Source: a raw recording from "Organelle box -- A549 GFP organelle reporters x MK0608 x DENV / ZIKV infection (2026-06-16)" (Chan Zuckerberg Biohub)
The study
Live human A549 lung adenocarcinoma cells, carrying one GFP organelle marker and one mCherry virus reporter per well, are filmed with or without dengue or Zika virus, and with the replication inhibitor MK-0608 or its solvent DMSO.

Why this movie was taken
It is one of 16 fields of the Zika virus plus DMSO (vehicle) well with this marker; other wells are uninfected or given MK-0608. Top left: GFP-TOMM20 (mitochondrial outer membrane), a maximum projection that may not span the cells' whole depth. Top right: label-free phase, one plane. Bottom left: mCherry pAL17, a ZIKV translocation sensor; from general knowledge, such sensors are anchored in the endoplasmic reticulum and move to the nucleus once cut by the viral protease. Bottom right: merge, GFP green, mCherry magenta. Spinning-disk confocal, 0.353 µm per pixel, gamma 0.7, fixed contrast; the brightest parts can saturate. Only 4 frames, at 0, 6, 12 and 18 h after the first; filming began a few hours after virus was added (exact time and dose not given). Cells can move, divide or detach unseen between frames. No bleaching, drift or focus correction. Fields of one well may overlap.

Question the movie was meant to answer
In a Zika-infected, vehicle-treated well, do the sensor's location and the mitochondria's shape and arrangement change over 18 h, and in which cells?

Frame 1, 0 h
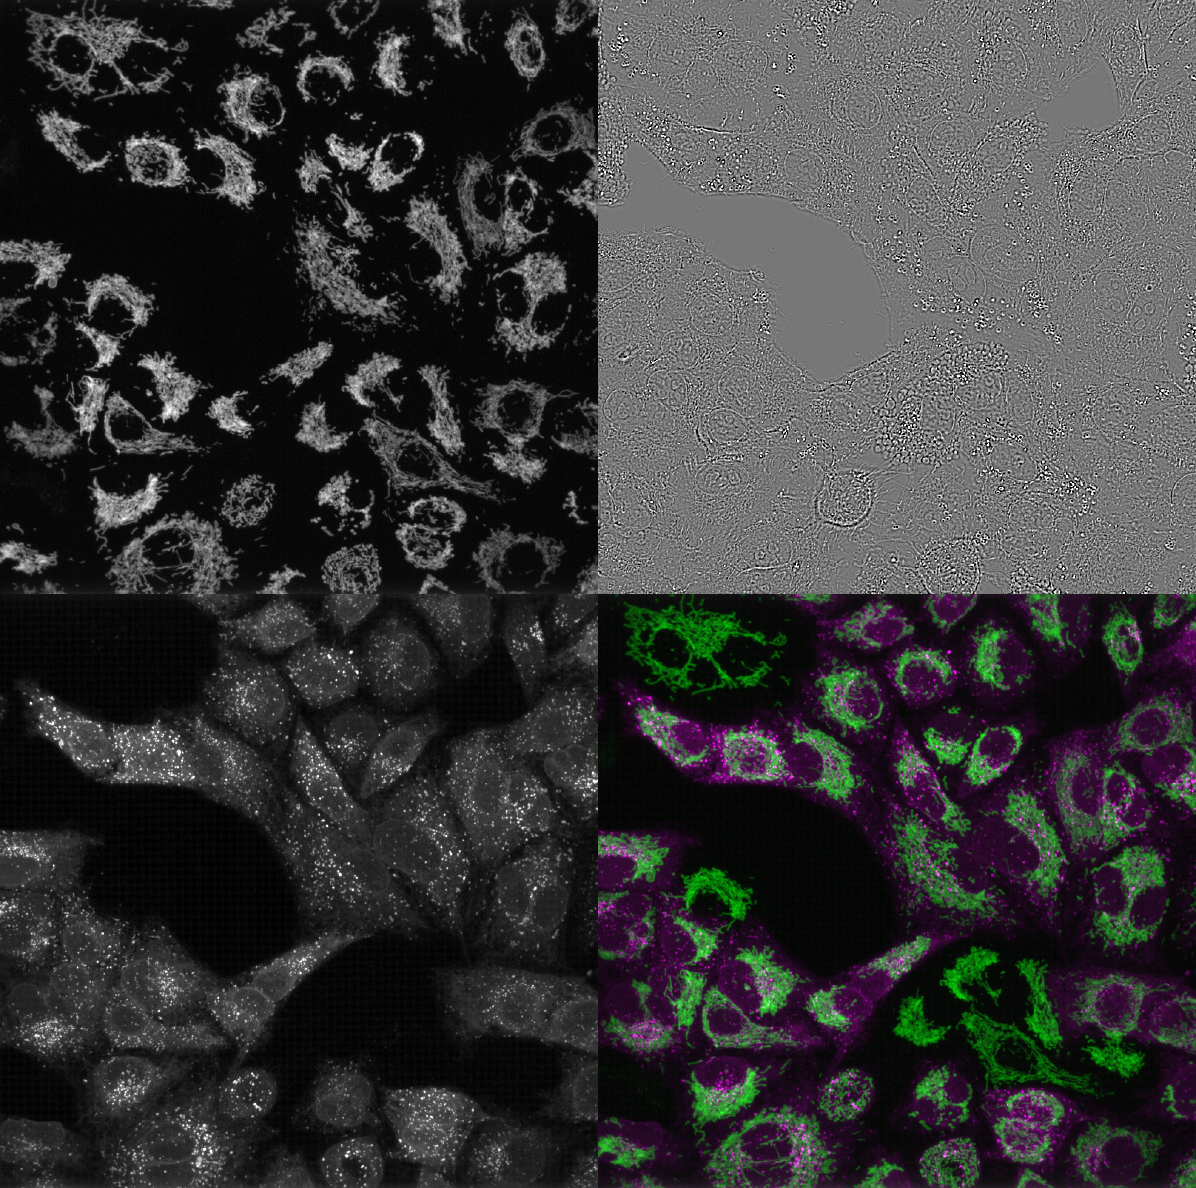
These A549 lung epithelial cells keep most of their mitochondria as a dense network around the nucleus, held there by microtubules and shaped by the balance of fusion and fission. TOMM20 outlines the outer membrane. Zika translates and replicates on ER membranes, and its NS2B-NS3 protease, active there, should cut the sensor so that mCherry moves into the nucleus. DMSO leaves replication unblocked, so the film asks whether cells cross that threshold and whether their mitochondria reorganise with it.

So far no cell shows clear sensor translocation: mCherry lies mostly in the cytoplasm, and a thin rim of it outlines many nuclei, as expected if uncut sensor sits in the ER and the nuclear envelope continuous with it. This fits infection too early for enough protease, or cells not infected; it does not exclude virus. The many sensor puncta are perhaps reporter accumulating in lysosomes or aggregates. Several cells, including a large one at the field's edge and a cluster beside the gap, carry TOMM20 but almost no sensor, so they cannot report infection.

Most mitochondria are tubular, often capping one side of the nucleus, while a few cells hold shorter, rounder pieces. Two cells near the lower edge have rounded up with short mitochondria dispersed through them; in one, sensor is excluded from a dark central patch, probably condensed chromosomes, so they are probably in mitosis. The monolayer is otherwise spread and attached, with an open gap. Such variation before any sensor response is the baseline for later changes.

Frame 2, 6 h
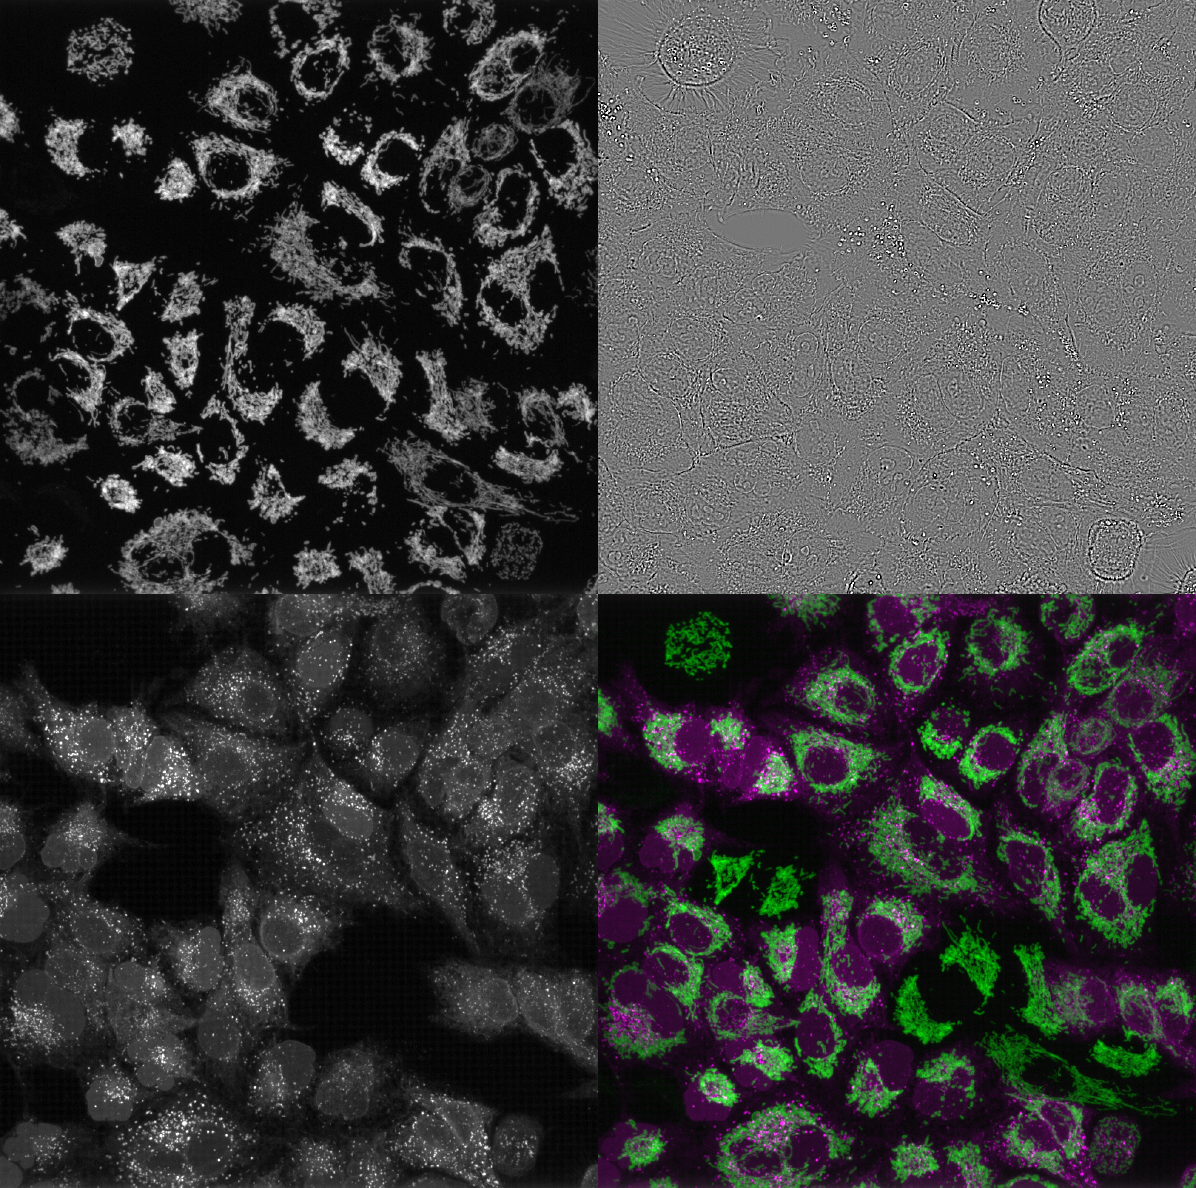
Zika protease has probably become active in many cells: sensor mCherry now fills numerous interphase nuclei evenly, making them brighter than their cytoplasm, most clearly across the left side, along the lower edge and in several cells at right. This is what cutting the sensor free of the ER should produce; a similar dengue reporter began moving to the nucleus about 8 h after infection (PMC9640912). Cytoplasmic puncta persist, so that pool has not all relocated. Infection looks asynchronous, since the large lower cell, which has two nuclei, and some upper cells show little or no nuclear enrichment.

Several of the filled nuclei on the left are already lobed or hollowed on one side, with puncta and mitochondria packed into the hollow. Mitochondria remain mostly tubular. Several sensor-positive cells pack short tubules into compact clumps beside the filled nucleus, but similar caps existed at 0 h and occur in sensor-free cells, so a viral effect is not established.

The monolayer is still active: cells have spread over most of the gap. Where the large sensor-free cell lay, a round cell with retraction fibres and dispersed short mitochondria is probably in mitosis. Two sensor-carrying cells, one near the lower edge and one at the upper edge, have also rounded with dispersed mitochondria and are probably dividing.

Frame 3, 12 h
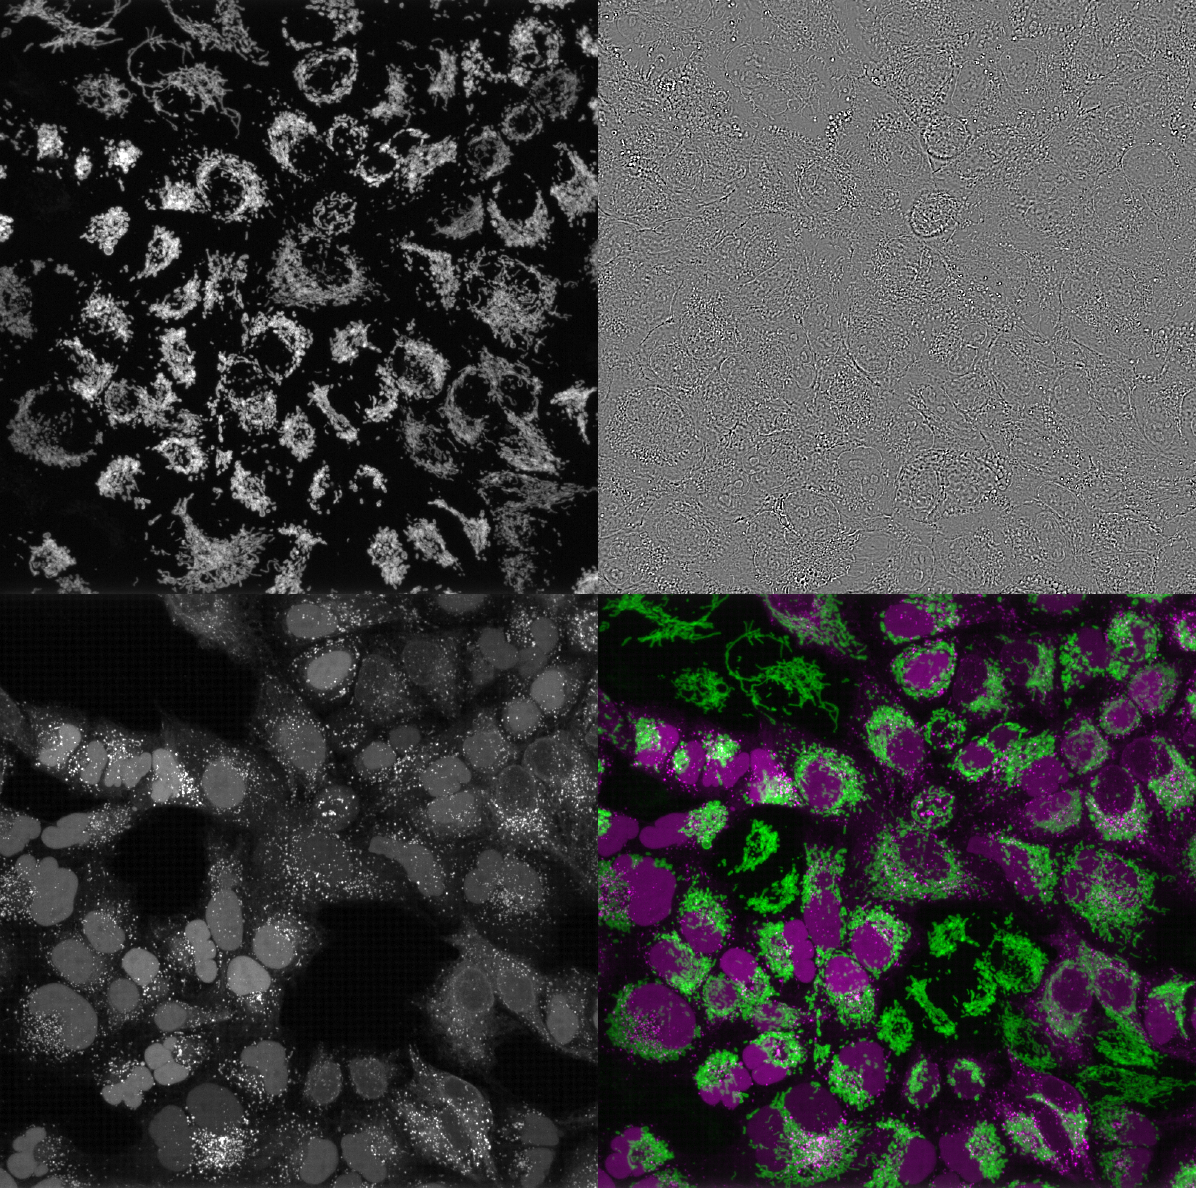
Zika protease activity has probably spread and its product accumulated: more interphase nuclei now hold cleaved mCherry, and many outshine their cytoplasm more strongly than at 6 h, with less diffuse signal left around them. The large lower cell, unresponsive earlier, now has both its nuclei filled, though dimly, with its puncta gathered beside them. Responses remain uneven; the large central cell and a puncta-rich cell at lower right show little enrichment. Many filled nuclei are lobed or bean-shaped, more plainly than at 6 h.

Mitochondria now look more fragmented in many sensor-positive cells, with short rods, granules and a few ring-like profiles packed against the nucleus, plus scattered pieces. This suggests fission outpacing fusion, perhaps from infection stress; in other work Zika fragments mitochondria in neural cells by 24 h (PMC7785723). Sensor-free cells in the right-hand patch have also shortened theirs, but may be infected too, so they are no uninfected control. Long tubules persist in other cells.

The rounded cells from 6 h are gone. Spread sensor-free cells with long, sparse mitochondria near one site are possibly daughters, and two neighbouring cells with dimly filled nuclei now lie where the lower one rounded, so a cell may have divided and its daughters responded. Two cells above the centre have newly rounded. The lower one, with mCherry spread evenly through it and dispersed mitochondria, is probably in mitosis; a cell at about that place had a filled nucleus at 6 h, so it may be infected. The gap has closed.

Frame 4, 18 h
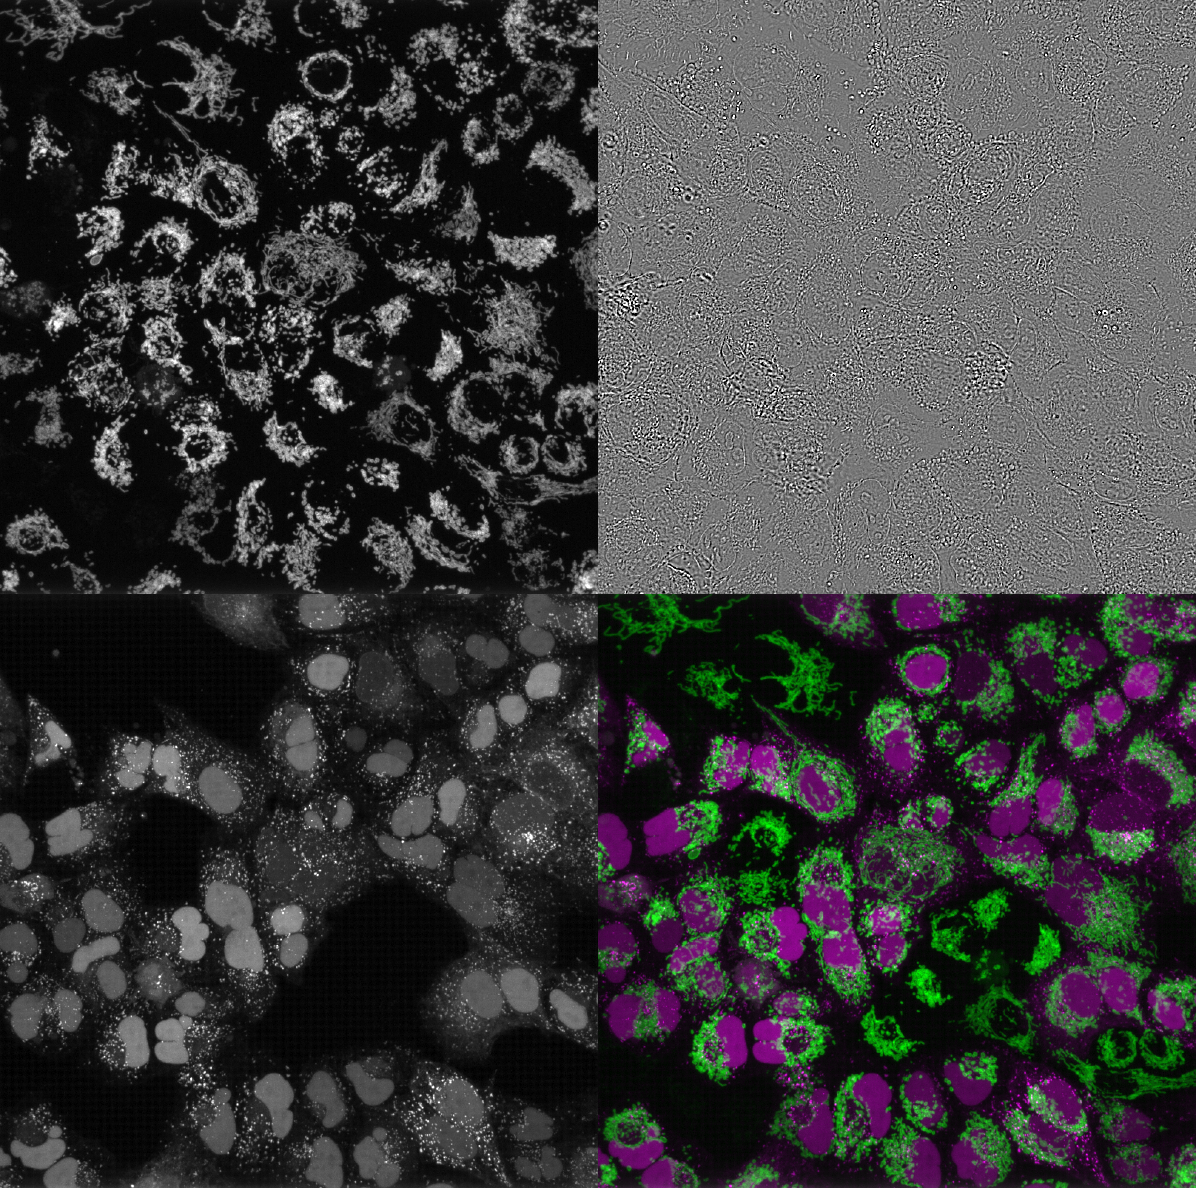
Cleaved mCherry has kept accumulating and has reached cells that lagged: paired nuclei at the right and both nuclei of the puncta-rich cell at lower right, little or no brighter than their cytoplasm at 12 h, are now filled, and many others are brighter over a dimmer cytoplasm. Zika protease is therefore probably active in most readable cells, although a product that builds up does not show whether the rate is rising. The large central cell and a large cell at upper right still show little enrichment, so they are uninfected or late.

The central cell also keeps a net of long tubules over and around its nucleus, while many responders hold rods and granules. The link is loose, because some responders keep tubules. Many filled nuclei remain bean-shaped or lobed, with mitochondria or puncta packed into the hollow. In neural cells, Zika gathers the ER into a compartment beside the nucleus and distorts the nucleus into a bean shape (PMC8699624), which might explain this.

Several cells have become rounded and granular, at least three with blurred, clumped TOMM20 as if lifting off. They are probably dying, though mitosis is possible, and one lies in the sensor-free patch, where infection is unreadable. The large lower cell with two filled nuclei is no longer recognisable, so it has moved, shrunk or detached. The cell rounded above the centre at 12 h has probably divided: two small nuclei with mCherry now occupy its site, although nuclear fragmentation could look similar.

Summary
Zika translates its polyprotein on the ER, where its NS2B-NS3 protease should also cut the anchored sensor and free mCherry to enter the nucleus. DMSO leaves replication unblocked. At 0 h the sensor lay mostly in the cytoplasm and around the nuclear rim, and A549 mitochondria formed mainly tubular networks around or beside nuclei. By 6 h many interphase nuclei had filled with mCherry, so protease activity had probably crossed a detectable threshold. By 12 h more cells had responded, including the large lower cell, and many nuclei had brightened. By 18 h most readable cells had filled nuclei, though a few, such as the large central cell, still showed little enrichment.

Mitochondria became shorter and more granular in many responders by 12–18 h, often packed beside the nucleus, while other cells kept tubules. The monolayer stayed active: cells closed most of the gap by 6 h and all of it by 12 h, and some rounded as if dividing at 0, 6 and 12 h. At 18 h several were rounded or granular, probably dying.

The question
Sensor location clearly changes: nuclei are not clearly enriched at 0 h, many are at 6 h, and more and brighter ones follow at 12 and 18 h, asynchronously across the field. Comparison fields support a viral cause: in one uninfected field with DMSO (6 h frame missing) and one with MK-0608, nuclei never filled. In two Zika fields with MK-0608, few nuclei had filled by 12 h but many had by 18 h, more dimly than here, so the drug seems to delay the response rather than abolish it.

Mitochondrial change is real but modest and less specific. Free mitochondrial ends rose from about 0.35 to 0.40 per µm of network over 18 h here, and similarly in another field of this well, but by only 0–2% in the two uninfected fields. They also rose in the two Zika fields with MK-0608, so shortening goes with virus exposure but is not clearly reduced by the drug. Many responders hold rods and granules, some keep tubules, one-sided caps already existed at 0 h, and sensor-free cells shortened theirs too. With one well per condition and six-hour gaps, a cell-by-cell link is not secure.

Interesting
Filled nuclei are lobed or bean-shaped in several cells at 6 h and in many by 12 and 18 h, with mitochondria or puncta in the hollow. Zika's ER compartment bends the nucleus this way in neural cells (PMC8699624); crowding, closely apposed nuclei or paired nuclei are alternatives. The shape is clear, the cause a guess, because unfilled nuclei at 0 h are harder to outline. Staining for dsRNA, NS3 and lamin, compared with MK-0608 wells, would test it.

The large central cell responds little through 18 h, and its mitochondria go from a one-sided mass to a tubular net over and around the nucleus. It may be uninfected, late or resisting replication. The low response is fairly sure, the reason unknown. Longer imaging followed by viral RNA FISH and NS3 staining could separate these.

Infected cells may still divide. The cell rounded above the centre at 12 h lies where a cell had a filled nucleus at 6 h, and two small nuclei with mCherry occupy its site at 18 h. A cell rounded near the lower edge at 6 h was followed by two neighbours with filled nuclei at 12 h, though it may have been infected before or after division. Confidence is low to moderate, because six-hour gaps hide identity and fragmentation could look similar. Imaging every 10 minutes with a DNA dye and a caspase reporter would distinguish them.

